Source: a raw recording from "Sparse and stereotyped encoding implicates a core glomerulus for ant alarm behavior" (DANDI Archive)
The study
The authors image odour-evoked calcium signals in the antennal lobe, the first smell centre, of living clonal raider ants (Ooceraea biroi), asking how alarm pheromones are represented across glomeruli and how alike this is between individuals.

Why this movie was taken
It is one of many recordings of ants given alarm pheromones, general odorants or paraffin oil (negative control); this ant belongs to the unilateral alarm pheromone set. The worker, 97-104 days into adulthood, expresses GCaMP6s in olfactory sensory neurons (ObirOrco-QF2, 15xQUAS-GCaMP6s; also ie1-DsRed). Right antennal lobe; stated orientation up lateral, right anterior, but the picture may be rotated or mirrored. 3% 6-methyl-5-hepten-2-one is given from 2.3 to 7.3 s. Two-photon, 40 volumes, 0-47.18 s, about 1.2 s apart; 0.385 µm per pixel, each panel about 148 µm wide. Left: fluorescence, brighter when calcium rises, dim planes boosted. Right: largest dF/F among planes against the first two volumes, black 0% or less to white +150%; falls are not shown. Both project 8 of 33 planes (35-140 µm deep, 15 µm apart), so depth is lost and structures between planes can be missed. Sideways shifts were corrected; depth drift and bleaching were not, and movement can give speckle, patches or bright edges on the right. Not chosen for its content; may be uneventful.

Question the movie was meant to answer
Does fluorescence in the antennal lobe change around the odour period, and if so where, when and for how long?

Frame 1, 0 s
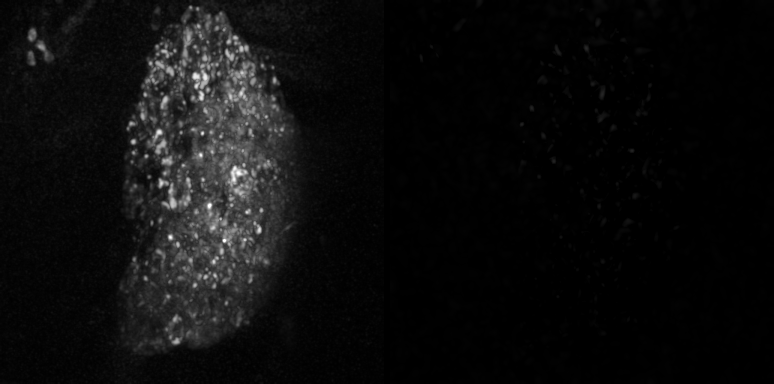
The olfactory sensory neurons of this worker send their axons from the antenna into the antennal lobe, and what we see here is GCaMP6s in those axons and their terminals. In insects generally, neurons sharing an odorant receptor converge on the same glomerulus, where they excite projection neurons and local interneurons. Ants have several hundred glomeruli, so an odour can be encoded by which ones become active. When odour opens receptor-Orco channels in the antenna, spikes reach the terminals, voltage-gated channels admit calcium to drive transmitter release, and GCaMP6s brightens. The alarm pheromone 6-methyl-5-hepten-2-one, due at 2.3 s, tests whether few or many glomeruli respond.

The lobe is now at rest, before odour. Labelled axons fill it with hazy neuropil studded with bright grains only a few micrometres across, probably axon bundles or clustered terminals rather than whole glomeruli. Uneven brightness here need not mean uneven activity, since axon density, reporter level and resting calcium all contribute. A small separate cluster lies outside the lobe; its identity is unclear. The dF/F map is nearly black, with only faint scattered flecks and no glomerulus-sized patch, as expected when this volume helps define the baseline; noise or slight movement probably explains the flecks.

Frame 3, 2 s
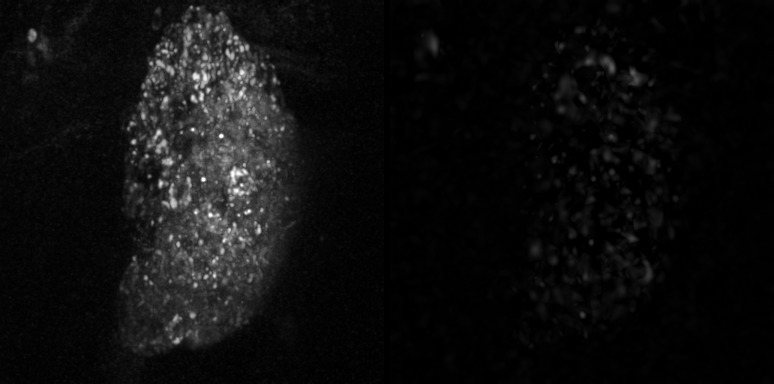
The sensory terminals show no convincing odour response yet. This third volume falls right around odour onset, so there has been little or no time for odour to reach the antenna, open receptor-Orco channels and load the terminals with calcium. The dF/F map has nonetheless changed from nearly black to faint speckle across the whole lobe, with a few broader, weak patches toward its narrow end.

Tissue movement probably explains much of this. In the small cluster outside the lobe, one body stays bright while its neighbours almost vanish, and many grains within the lobe change together, as if the brain had shifted in depth, perhaps through muscle contraction or haemolymph pumping. The first two volumes also define the baseline, so this is the first one free to depart from it. The broader patches could still be the start of glomerular activation; calcium rising in the same places in later volumes would support that.

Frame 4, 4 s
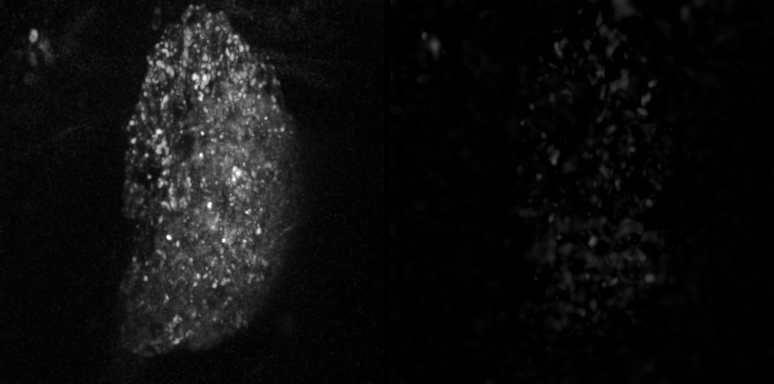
The sensory terminals still show no clear glomerular response, although this volume comes a little over a second into the odour. The weak patches near the lobe's narrow end have mostly faded or been replaced by others instead of growing, which favours tissue movement over the start of activation there. The small cluster outside the lobe supports this: its dim neighbours have reappeared, while many grains within the lobe have dimmed or been replaced, as if the brain had moved again in depth.

Faint dF/F patches now run together across the broader part of the lobe, below a fairly straight boundary. Weak calcium entry into several sets of terminals could produce this, but a boundary crossing the whole lobe would more readily come from movement while the planes were being scanned.

Receptor neurons usually respond within a few hundred milliseconds, and GCaMP6s rises over a similar time. Either odour is reaching the antenna late, or any response is weak or lies between the planes shown.

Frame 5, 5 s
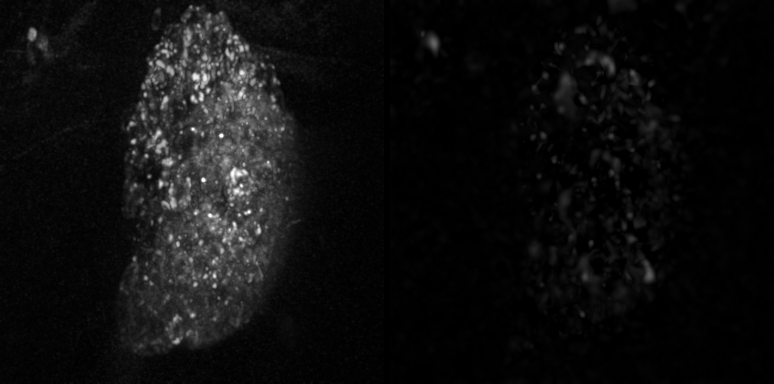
The sensory terminals still give no decisive odour response, although this volume lies over two seconds into the pulse. Smooth dF/F patches are back: an elongated one, roughly 10 by 20 µm, along one flank of the narrow part, an arc nearer the tip, and a pair in the broad part. Their size would suit single glomeruli, where axons sharing a receptor would load with calcium together. But the flank patch and the arc already lay in these places at 2 s, right at odour onset, and had nearly gone at 4 s. Odour-evoked calcium would not be expected so early, nor to vanish and return while odour continues.

The brain slipping back toward its 2 s depth explains them better. The neuropil under the narrow-end patches is slightly brighter in fluorescence in both volumes, as either cause would produce. The straight-edged band of patches has gone, many bright grains have again been replaced, and the cluster outside the lobe, where no odour-evoked response is expected, also shows a positive dF/F signal. A rise that stays in place through such shifts would favour activation.

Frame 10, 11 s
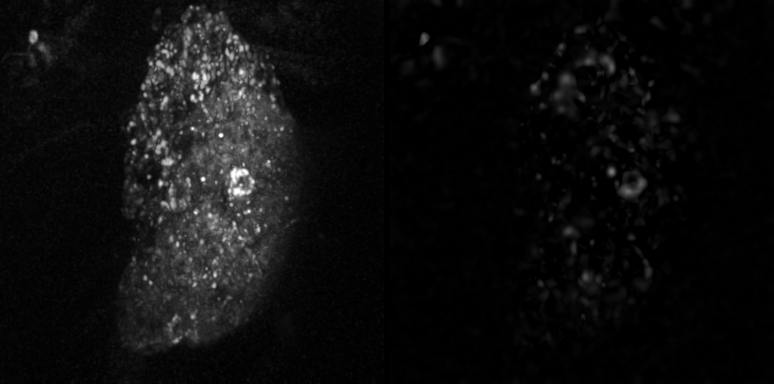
The sensory terminals of one glomerulus now give the first convincing calcium rise. Its terminals, a broken ring about 10 by 13 µm in the middle of the lobe, were already bright at rest. A faint arc showed on the side toward the broad part at 6-7 s, strengthened at 8 s, became a thin, complete ring at 10 s and is clearly stronger now. Relative to its surroundings, the whole glomerulus is about 45% brighter in fluorescence than before odour, more than elsewhere in the lobe. The darker centre would fit receptor axons ending mainly in the outer shell.

This rise built up over several volumes while other tissue shifted back and forth, so calcium entry is much more likely than movement. It emerged around the end of the pulse, which does not make it spontaneous. In a second recording of this ant given the same odour, the same glomerulus brightens over the same seconds. With 4-methyl-3-hexanol it does not brighten, while two other glomeruli rise strongly only from about 6 s, so odour probably reaches the antenna late here. A slow, odour-evoked response is the best reading.

The smooth patches near the narrow end lasted until about 8 s, vanished at 10 s and returned together, so they look more like depth shifts than glomerular activation.

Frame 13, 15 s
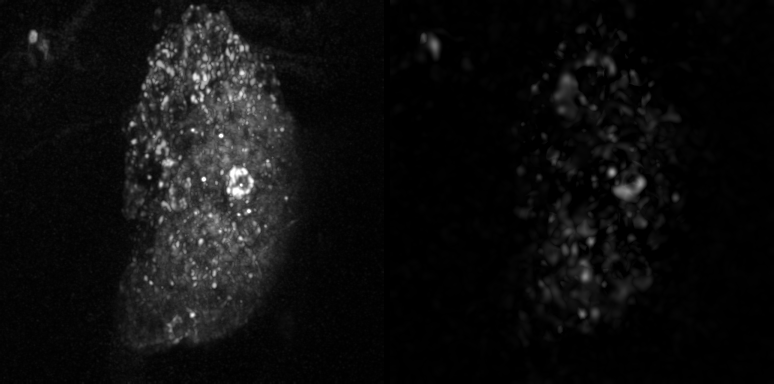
The sensory terminals of the ring-shaped glomerulus stay bright, more than seven seconds after the odour ended. The ring remains at 12 s, when the smooth patches near the narrow end and a small round spot beside it vanish, and is still there when both return at 13 s. Surviving these apparent depth shifts favours raised calcium in this glomerulus. GCaMP6s usually decays within a few seconds, so a real signal lasting this long would need continued calcium entry, perhaps from lingering odour or prolonged receptor-neuron firing.

Its further strengthening is less certain. The dF/F ring has become a lopsided crescent, brightest on the side toward the broad part of the lobe, as if a different slice of its shell were now in the plane. Speckle has also spread through the broad part, and the cluster outside the lobe is brighter too, so slow depth drift probably adds to the rise. No second glomerulus shows an equally steady signal.

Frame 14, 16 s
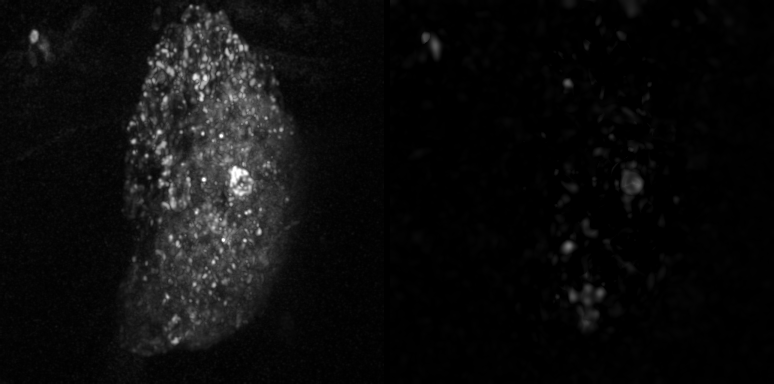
The ring-shaped glomerulus still appears to hold raised calcium in its sensory terminals, nearly nine seconds after odour offset, but part of its peak at 15 s was probably movement. Within one volume the bright crescent has become a fainter, almost filled disc, and in the fluorescence view the brightest terminals now lie on the opposite side of the rim, toward the narrow end. Calcium decay would dim the same terminals in place; this switch instead suggests that another slice through the glomerulus has come into view. The filled disc is about as strong as the ring was at 12 s, the last similar shift, so calcium has probably levelled off.

The rest of the lobe agrees: the speckle in the broad part has largely gone, along with the smooth patches near the narrow end and the round spot beside the ring, as in the 12 s shift. A rosette of small dF/F spots has appeared toward the broad end, and the grains there are about half as bright again in fluorescence. It could be another glomerulus activating late, but whole grains appearing in one volume, together with this shift, are more likely to have moved into a sampled plane unless they persist.

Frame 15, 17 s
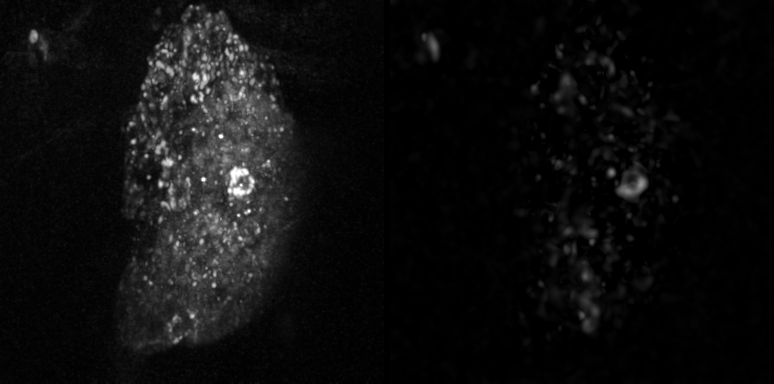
The ring-shaped glomerulus probably still holds raised calcium in its sensory terminals, nearly ten seconds after odour offset, while the brain appears to have slipped back toward its 15 s depth. The dF/F disc is again a crescent, strongest toward the broad part of the lobe, and in the fluorescence view bright terminals surround the dark core more evenly. The round spot beside it, the smooth patches near the narrow end and the speckle in the broad part have returned with it. Fresh calcium entry would be unlikely to switch all of these together within one volume, so the crescent's recovery is not evidence of a new response.

The glomerulus remains positive in both apparent positions, which still favours a sustained rise, although slow drift could contribute. The rosette toward the broad end has broken up into diffuse patches after a single volume, so it was probably displacement, not a second glomerulus activating late.

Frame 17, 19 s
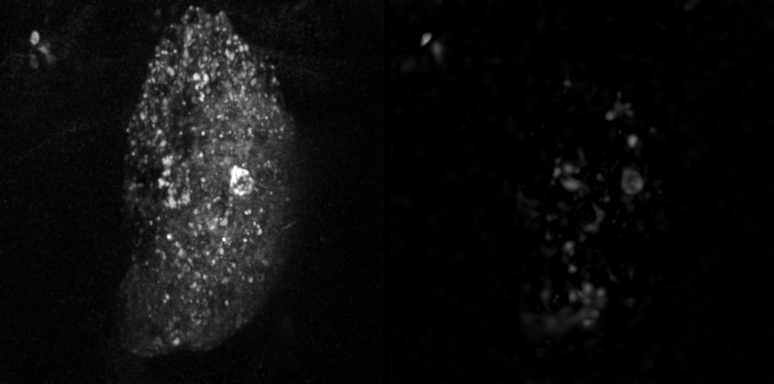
The ring-shaped glomerulus still appears to hold raised calcium in its sensory terminals, almost 12 seconds after odour offset, while the brain has probably shifted in depth again. At 18 s its dF/F crescent was nearly as strong as at 17 s even though the speckle in the broad part of the lobe had faded, so its signal does not simply follow that of the surrounding tissue. By 19 s it has become a fainter, almost filled disc, with its brightest terminals toward the narrow end, much as at 16 s. This abrupt dimming is therefore poor evidence of calcium decay.

The rosette near the broad end has returned with the disc. Its recurrence in the same apparent position strengthens the case for displacement over late activation. A pair of patches across the lobe from the ring and a curved patch in mid-lobe appeared in this same volume, so they probably share that cause unless they outlast the next shift.

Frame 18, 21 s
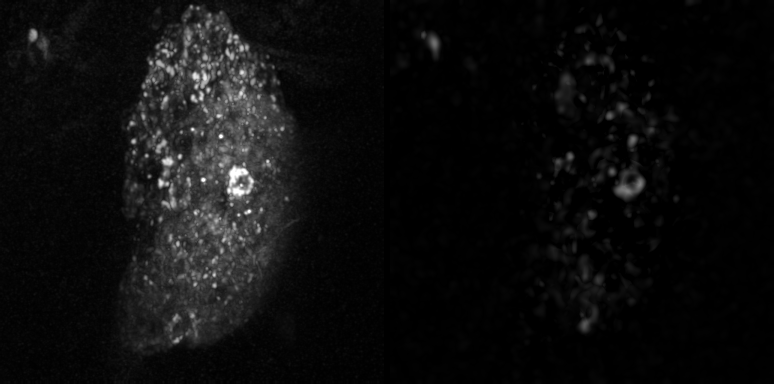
The ring-shaped glomerulus probably still holds raised calcium in its sensory terminals nearly 14 s after odour offset, and the brain seems to have returned toward its 15 and 17 s depth. The filled disc is again a crescent around a dark core, strongest toward the broad part of the lobe, while in the fluorescence view bright terminals encircle the core more evenly. The small round spot beside it and a smooth patch near the narrow end have come back too, so the stronger dF/F is poor evidence of renewed calcium entry.

The rosette and mid-lobe curved patch have gone, and the pair across the lobe has shrunk to small spots. Failing to outlast the shift, they were probably displacement.

A second, fainter ring of terminals near the broad end is back in the fluorescence view. It was already there before odour and broke up only in the 19 s volume, so it is probably another glomerulus's labelled shell slipping out of a sampled plane and back. It shows little dF/F, which makes it a useful contrast: a ring of resting terminals alone does not produce the active glomerulus's signal.

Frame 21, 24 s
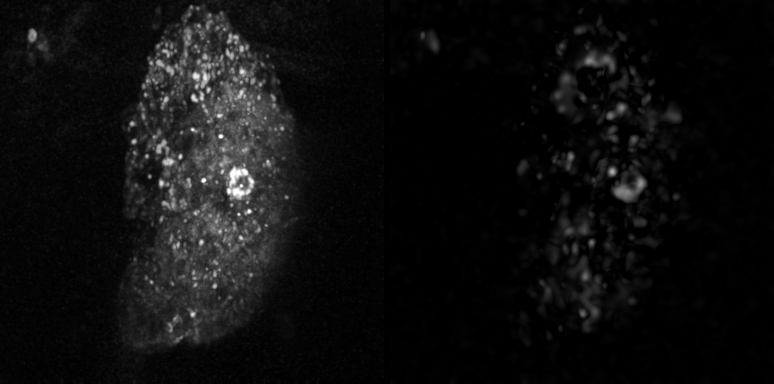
The ring-shaped glomerulus probably still holds raised calcium in its sensory terminals, more than 16 s after odour offset. Its dF/F crescent and dark core persist through four successive volumes, level at first and slightly stronger at 24 s. Meanwhile, the speckle in the broad part of the lobe fades at 22 s and then returns, and the cluster outside the lobe flares at 22 s and falls back, so the ring does not simply follow the tissue around it.

The lack of decay suggests that receptor-neuron firing or odour persists, although a lasting depth offset from the baseline volumes could inflate the plateau. The lopsidedness need not mean uneven activity: terminals toward the narrow end were already brightest before odour, leaving less room for a proportional rise.

By 24 s, patches at the narrow end, the round spot beside the ring and speckle in the broad part have all strengthened together. Some also brighten in fluorescence, but they have repeatedly come and gone as a group, so movement is likelier than widespread activation. The second ring near the broad end keeps its place, brighter along one side and with little dF/F.

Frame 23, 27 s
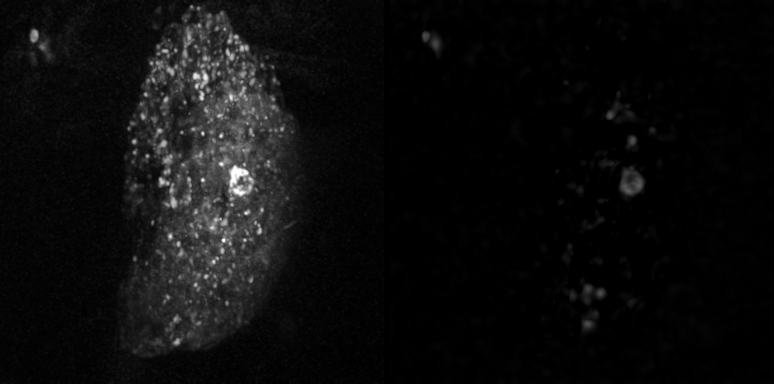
The ring-shaped glomerulus most likely does hold raised calcium in its sensory terminals, nearly 20 s after odour offset. Little changed at 25 s. By 27 s the speckle, the narrow-end patches and the round spot beside the ring have nearly all vanished together, so the brain has probably moved back closer to its baseline depth. This glomerulus nevertheless stays positive as an even, almost filled disc, at least as strong as at 16 and 19 s. A lasting depth offset therefore cannot explain all of its signal, and the stronger crescent was probably real calcium exaggerated by displacement.

The rosette near the broad end has returned for a third time, again with the disc, and its grains are again about half as bright again in fluorescence. Switching fully on and off within single volumes, in step with the shifts, fits grains moving through a sampled plane. If this is the better-matched depth, though, a second, weaker active glomerulus hidden at other depths cannot be excluded. The cluster outside the lobe remains positive, so alignment is imperfect.

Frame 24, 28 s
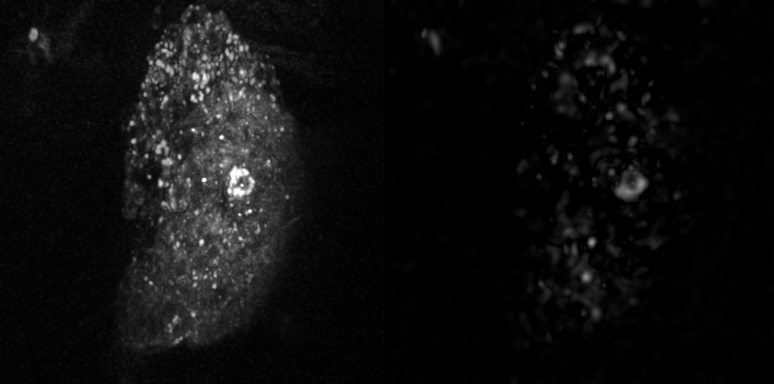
The ring-shaped glomerulus keeps its raised calcium signal about 21 s after odour offset, while the brain has probably slipped away from its 27 s depth again. The glomerulus's even dF/F disc has become a slightly wider crescent, strongest toward the broad part of the lobe. In fluorescence, its terminals encircle the dark core more evenly. This would fit a slice moving from nearer the shell's edge toward the middle of the glomerulus, where the core is wider. The crescent's extra strength is therefore poor evidence of new calcium entry.

Speckle across the lobe and smooth patches near the narrow end have returned in the same volume, as in earlier shifts. The rosette has broken into scattered spots, so it still appears only at the other depth. That fits either displacement or a weakly active glomerulus now out of plane, and this volume cannot separate them. Only the ring-shaped glomerulus is clearly positive at both apparent depths.

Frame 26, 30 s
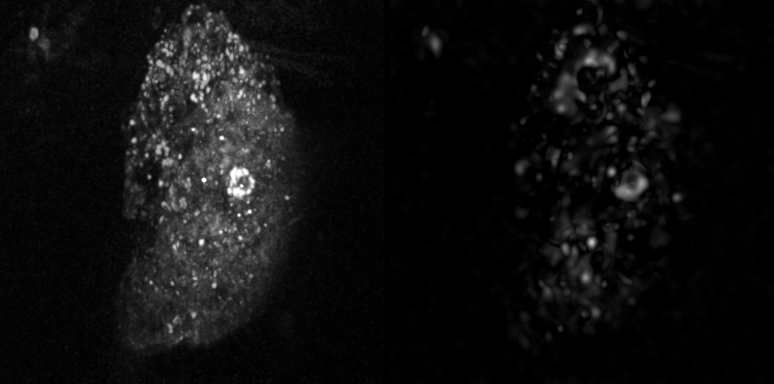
The ring-shaped glomerulus keeps its raised calcium signal about 23 s after odour offset, with no clear sign of new calcium entry and none of decay. Its dF/F crescent and dark core hold their shape through 29 and 30 s, strengthening by only about a tenth, and its terminals still encircle the core in fluorescence.

The tissue around it changes more. The smooth patches at the narrow end, the round spot beside the ring and patches along both flanks strengthen step by step over these two volumes, and several become brighter in fluorescence too. Calcium entry could do this, but the narrow-end patches border a dark area where the signal is at or below baseline, and all have faded together in earlier shifts. Gain beside no gain or loss suggests bright terminals have moved relative to the baseline, so this is probably slow depth drift, this time without an abrupt jump. The glomerulus strengthens much less than these patches, further separating its signal from general displacement.

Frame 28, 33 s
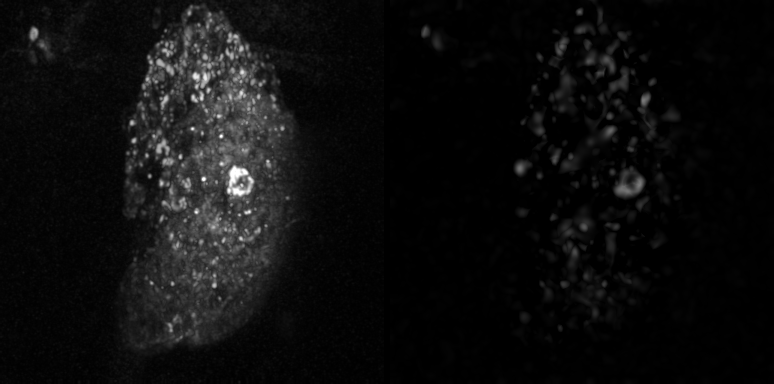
The ring-shaped glomerulus still holds a raised calcium signal in its sensory terminals, about 25 s after odour offset, while the brain has probably moved back toward its baseline depth. Little changed at 31 s. By 33 s the narrow-end patches, the round spot beside the ring and the brightest spots in the broad part have faded together, and the cluster outside the lobe has dimmed too.

The glomerulus dims much less. Its dF/F is now between crescent and disc, with the core still visible, and its brightest terminals in fluorescence have shifted toward the narrow end, as at 16 and 19 s. This suggests an intermediate slice, so the modest dimming cannot be read as calcium decay. That the signal survives as the surrounding offset shrinks again favours a real, lasting rise.

A small spot on the opposite flank also persists, slightly stronger. It could be another active site, but bright terminals moved relative to baseline could produce it. The rosette has not clearly re-formed, so this volume does not strengthen it as a second glomerulus.

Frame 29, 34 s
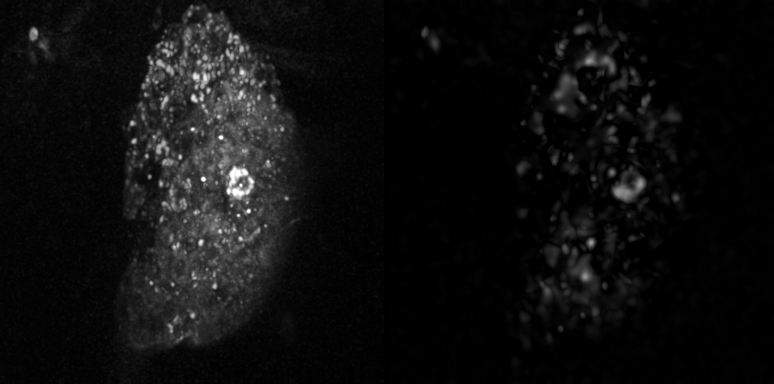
The ring-shaped glomerulus still carries a raised calcium signal in its sensory terminals, nearly 27 s after odour offset, while the brain has probably slipped away from its baseline depth again. Its dF/F is once more a strong crescent facing the broad part of the lobe, and in fluorescence its terminals encircle the dark core more evenly. The narrow-end patches, the round spot beside the ring and the speckle in the broad part return in the same volume, so the strengthening is poor evidence of new calcium entry. It also shows that the dimming at 33 s was not lasting decay.

The spot on the opposite flank, which I considered as another active site at 33 s, has faded as the depth changed, so displacement is now likelier. A smooth patch with a bright centre is back in the broad part. It is about the size of a glomerulus, but it was there from 28 to 31 s, vanished at 33 s and returns with this shift, so it too is probably displacement, not another glomerulus becoming active.

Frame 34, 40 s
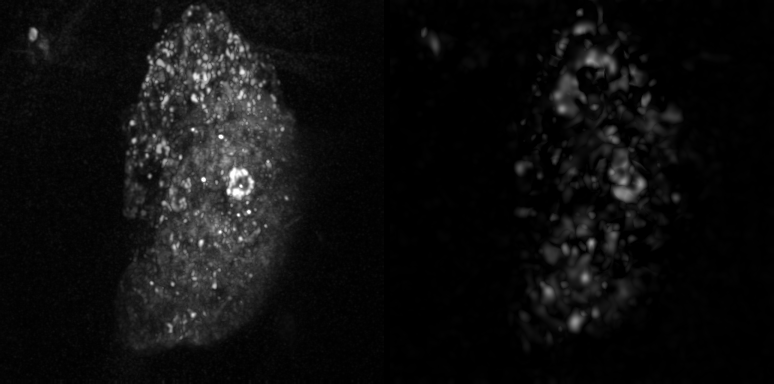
The ring-shaped glomerulus keeps its raised calcium signal almost 33 s after odour offset, and a neighbour may now be joining it. The crescent barely changes from 34 to 36 s. At 38 s a second dF/F patch, roughly 10 by 15 µm, appears against its narrow-end side and stays through 40 s, becoming mottled around a darker centre.

Its size and sudden start would suit calcium entering the terminals of an adjacent glomerulus. The crescent and most surrounding patches do not jump with it, unlike in earlier whole-lobe shifts. Fluorescence rises with it by about a tenth in the part beyond the ring, and more along a thin process, probably an axon or small bundle, reaching from the ring's narrow-end rim. Starting 30 s after the odour, it would more likely be spontaneous firing than a direct odour response. Local tissue displacement bringing that process into a sampled plane remains possible.

The smooth patch with a bright centre in the broad part has persisted, but so have the narrow-end patches that mark the displaced depth, so its persistence does not yet favour activation. A spot near the broad end brightens abruptly at 40 s in both views, too recently to interpret.

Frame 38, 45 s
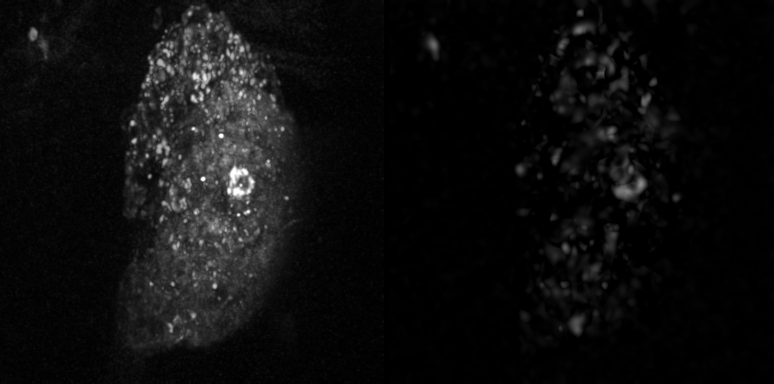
The ring-shaped glomerulus keeps its raised calcium signal almost 38 s after odour offset, while the neighbouring patch fades. The crescent barely changes, yet the narrow-end patches dip at 41 s, strengthen at 42 s, stay strong at 44 s and largely fade by 45 s. This again separates the glomerulus from the general movement, though some displacement probably still exaggerates its crescent, as its terminals encircle the core much as before.

The neighbouring patch drops by about a third at 41 s and is down to about half its 40 s strength by 45 s, and the thin process beside it dims in fluorescence too. It does not recover when the narrow-end patches reach their strongest at 42 s, so general displacement does not explain its fading. A sudden start followed by a decline over several seconds would suit a brief burst of firing whose calcium is now clearing, although a thin process drifting out of its plane could look similar.

The spot near the broad end that flared at 40 s has also dimmed, in both views, and could have either cause. The smooth patch with a bright centre fades at 45 s with the narrow-end patches, supporting displacement for that one. The cluster outside the lobe strengthens, so the brain is not simply back at baseline depth.

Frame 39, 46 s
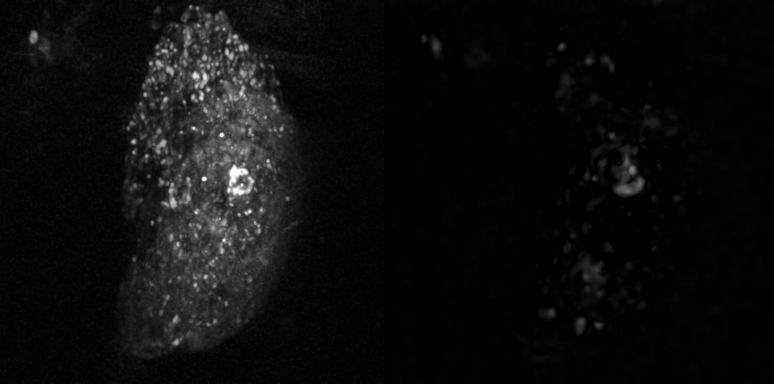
The ring-shaped glomerulus keeps its raised calcium signal about 39 s after odour offset, as the brain probably slips back toward its baseline depth. The narrow-end patches and much of the speckle fade within one volume, the cluster outside the lobe dims, and the ring's brightest terminals shift toward the narrow end, as at 16, 19 and 33 s. The glomerulus as a whole dims by less than a fifth, so general displacement cannot easily explain its signal, nor is this clear calcium decay.

The neighbouring patch also survives, with a small bright spot, although the narrow-end patches have almost gone. This supports residual calcium over general displacement there. It overlaps the ring's narrow-end rim, so some of its signal may come from the same glomerulus's terminals.

The spot near the broad end that flared at 40 s has nearly gone, and only scattered spots remain there. One glomerulus therefore gives the only consistently supported rise. Its slow start and lack of clear decay are not reasons to call it spontaneous: in a second recording with this odour, this ant's same glomerulus also rises slowly and stays bright to the end.

